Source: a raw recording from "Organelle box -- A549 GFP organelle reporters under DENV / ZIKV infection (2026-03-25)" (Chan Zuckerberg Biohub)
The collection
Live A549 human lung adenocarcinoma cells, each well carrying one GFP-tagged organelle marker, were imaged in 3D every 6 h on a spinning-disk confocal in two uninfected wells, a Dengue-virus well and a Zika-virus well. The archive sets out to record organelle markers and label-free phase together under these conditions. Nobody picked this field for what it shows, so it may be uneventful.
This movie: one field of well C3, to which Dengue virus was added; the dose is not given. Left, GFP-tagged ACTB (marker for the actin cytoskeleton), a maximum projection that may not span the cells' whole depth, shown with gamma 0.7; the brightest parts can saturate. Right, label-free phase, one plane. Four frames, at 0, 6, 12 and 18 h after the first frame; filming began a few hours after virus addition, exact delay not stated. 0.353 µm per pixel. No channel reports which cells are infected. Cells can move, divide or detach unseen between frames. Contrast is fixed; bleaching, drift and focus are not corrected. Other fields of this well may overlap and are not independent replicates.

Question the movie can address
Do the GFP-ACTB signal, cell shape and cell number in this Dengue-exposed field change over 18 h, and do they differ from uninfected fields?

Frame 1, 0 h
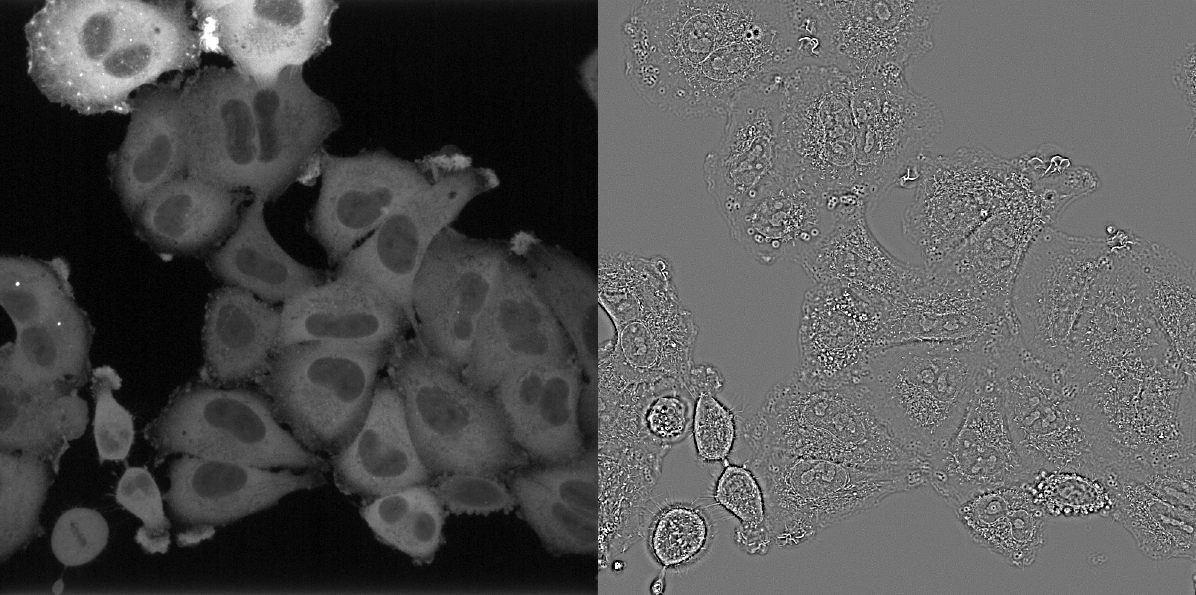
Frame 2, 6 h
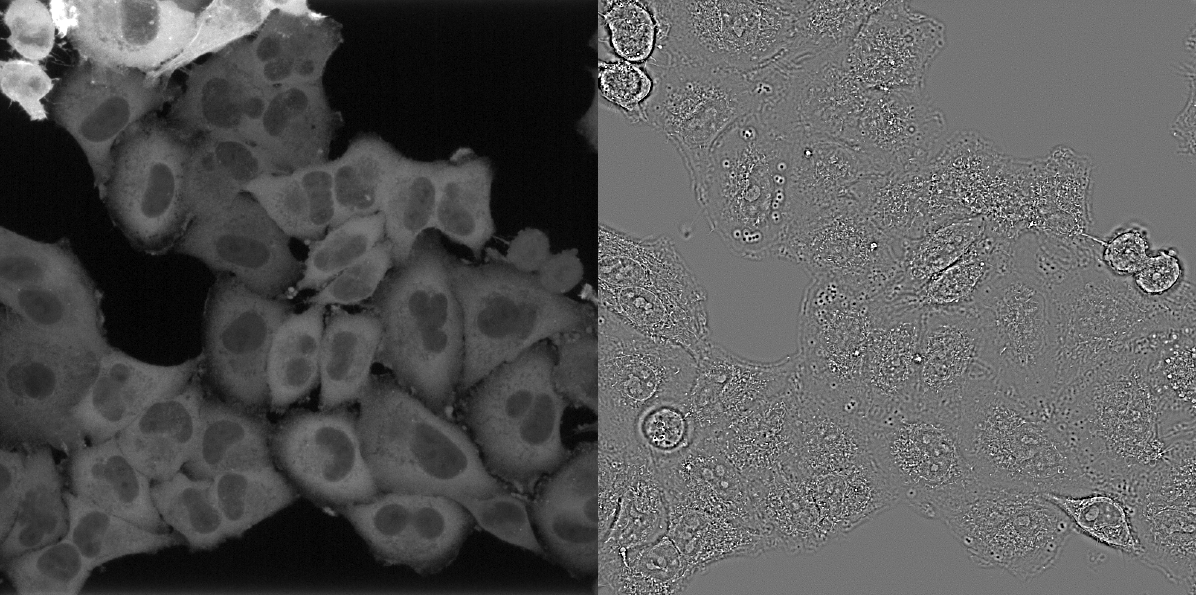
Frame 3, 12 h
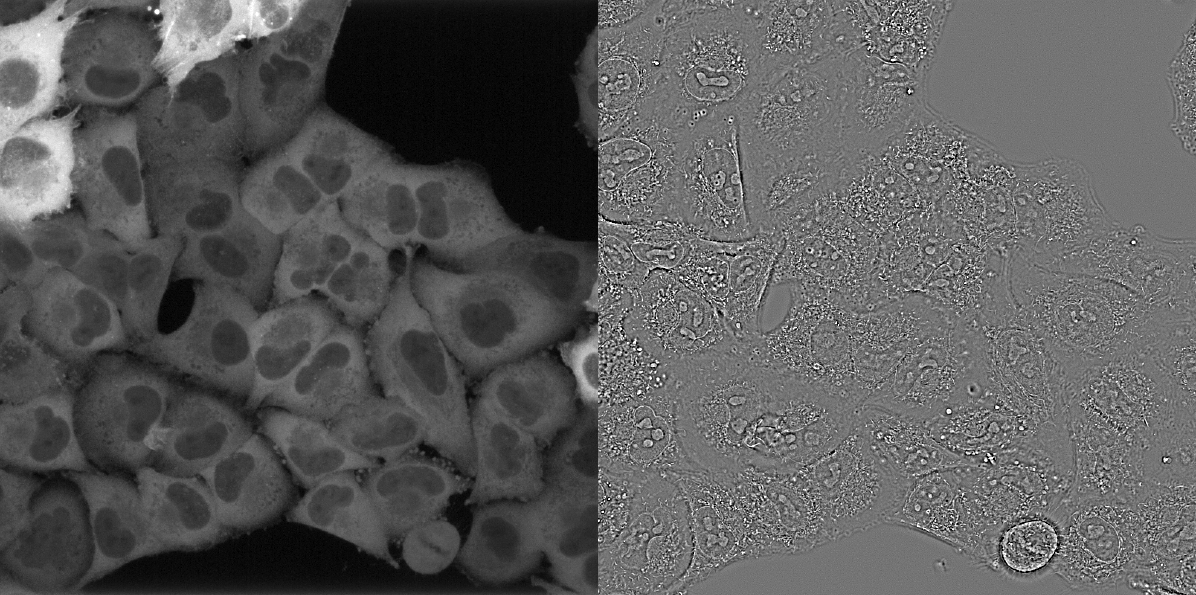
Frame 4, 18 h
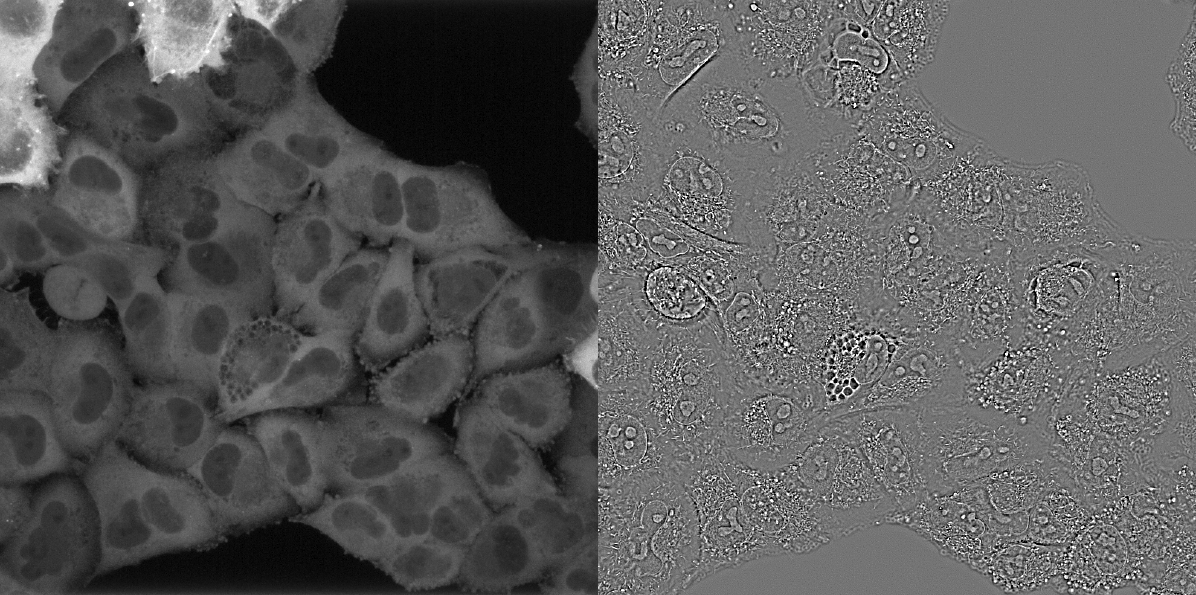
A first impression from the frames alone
Rounded ACTB-poor zones build up beside nuclei, and nuclei curve around them. Zones about 10-20% poorer in ACTB than the cytoplasm are almost absent at 0 h, present in a few cells at 6 h and in about ten at 12 h. They are paler than vacuoles, so they look like organelle-crowded cytoplasm that displaces the actin pool. Flaviviruses gather ER into perinuclear compartments (PMC10754076), and the timing is compatible with that. Golgi or centrosome regions in more crowded, taller cells could look the same. By eye the zones are fewer and fainter in uninfected fields.

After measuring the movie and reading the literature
Pale actin-poor patches beside nuclei in Dengue-exposed cells
In two fields of one Dengue-exposed well, pale patches slightly poorer in actin were seen beside 28 of 74 nuclei at 12-18 hours but beside only 4 of 122 uninfected nuclei; virus-remodelled membranes may be crowding out the actin, but nothing here shows which cells are infected or what fills the patches.

The claim needs naive scoring, replicate Dengue wells, and viral, ER and Golgi labels. None was available. Two automated detectors also failed to recover the rise, so what follows rests on my visual scoring, done on shuffled tiles after I had already seen the fields.

What is seen: smooth rounded areas beside nuclei, paler than cytoplasm in GFP-actin. In the main field they are present in two cells at 6 h, plain at 12 h and more diffuse at 18 h. Of 15 hand-placed points, ten had 73-90% of neighbouring actin signal; five showed no measurable deficit.

Two scoring rounds on different nuclei gave 0/39 Dengue nuclei at 0 h, 2/23 at 6 h and 28/74 at 12-18 h, against 0/52, 1/36 and 4/122 uninfected, and 3/29 late in Zika. Crowding does not account for this: across quartiles of local cell cover the odds ratio was 13.7, and in crowded surroundings Dengue had 21/56 late zones against 3/79 uninfected. This applies to two fields of one Dengue well. Taken by field, two against three, it cannot reach conventional significance, and a well effect remains possible.

The claim that nuclei curve around the zones is not supported. Solidity did not differ between conditions and within Dengue ran the other way; indented nuclei without zones are common in uninfected cells.

A maximum projection of limited depth could shape how the zones look, but it was used in every well and so does not readily explain the difference. Local ratios are insensitive to bleaching.

Cause is untested. The best proposal is remodelled ER gathered beside the nucleus, partly excluding actin. Phase texture was lower over the better-detected zones, though mixed in hand-placed points and higher in the two 6 h zones. Few Zika zones also count against a general flavivirus effect here. An altered Golgi or centrosome region is the main biological rival.

The nearest paper opened, PMC10754076, reports Zika and Dengue replication compartments of matching place and size, labelled by ER. PMC9640912 reports rising perinuclear ER in live Dengue infection. PMC10766649 reports F-actin gathering near the nucleus under Zika. Only the pale GFP-actin appearance would be new. The record has no paper and reports nothing of this.

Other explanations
1. Normal or infection-altered Golgi/centrosome region (about 20%). For: same position; some uninfected cells score positive (4/122 strict, 18/122 lenient late). Against: local crowding does not explain it, and uninfected2_5 shows 2/42 late despite indented nuclei. An infection-altered Golgi is not excluded.
2. Well effect: clone, plating, height, focus or medium in C3 (about 17%). For: one Dengue well only; untestable here. Against: 0/39 in the same well at 0 h; local brightness similar to uninfected (0.181 v 0.175) and including it leaves the Dengue term.
3. Scoring bias or projection artefact (about 8%). For: scorer had seen the fields; automated measures agree weakly; a maximum projection that may not span the cell can hide or create pale areas where organelles fill the imaged depth, or show out-of-focus nuclear lobes. Against: the same projection is used in every well; two rounds on different nuclei agree; in several binucleate cells the zone lies outside both nuclei.

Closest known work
Nearest: PMC10754076 (opened by passage): Zika and Dengue concentrate ER in perinuclear main replication compartments, 50-300 square micrometres, rising from 16 h. Same: place, size, approximate timing. Differs: ER label and infection markers; the passages read describe no actin deficit. What remains new is only the pale GFP-actin appearance, if the zones are these compartments. PMC10766649 (opened by passage): Zika draws F-actin to the perinuclear region with NS1 in Huh7 cells; opposite sign, fixed cells, F-actin rather than total GFP-actin. PMC9640912 (opened by passage): live perinuclear ER signal rises in Dengue infection; no actin. Abstracts only: PMC11915877 (JEV NS1 concentrates perinuclear ER), PMC5915449 (perinuclear Zika factory in Vero), PMC2930870 and PMC7088618 (Dengue and actin in endothelial-type lines).

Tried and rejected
Threshold blob detector outlined nuclei and edges; discarded. Deepest-deficit measure found dips near 10% in every condition; it did not separate Dengue, but did put Zika below uninfected late (p=0.02), not matched by the visual count. Disc matched filter: weak agreement, no rise in Dengue. These do not reliably find visible zones, so they neither refute nor confirm the rise. Round 1 under-sampled Zika (5-9 nuclei found per frame). Nuclear bending tested by solidity, not supported. Crowding tested and rejected as sufficient. Could not be run: naive scoring, second Dengue well, ER, Golgi or viral labels, z-stacks.

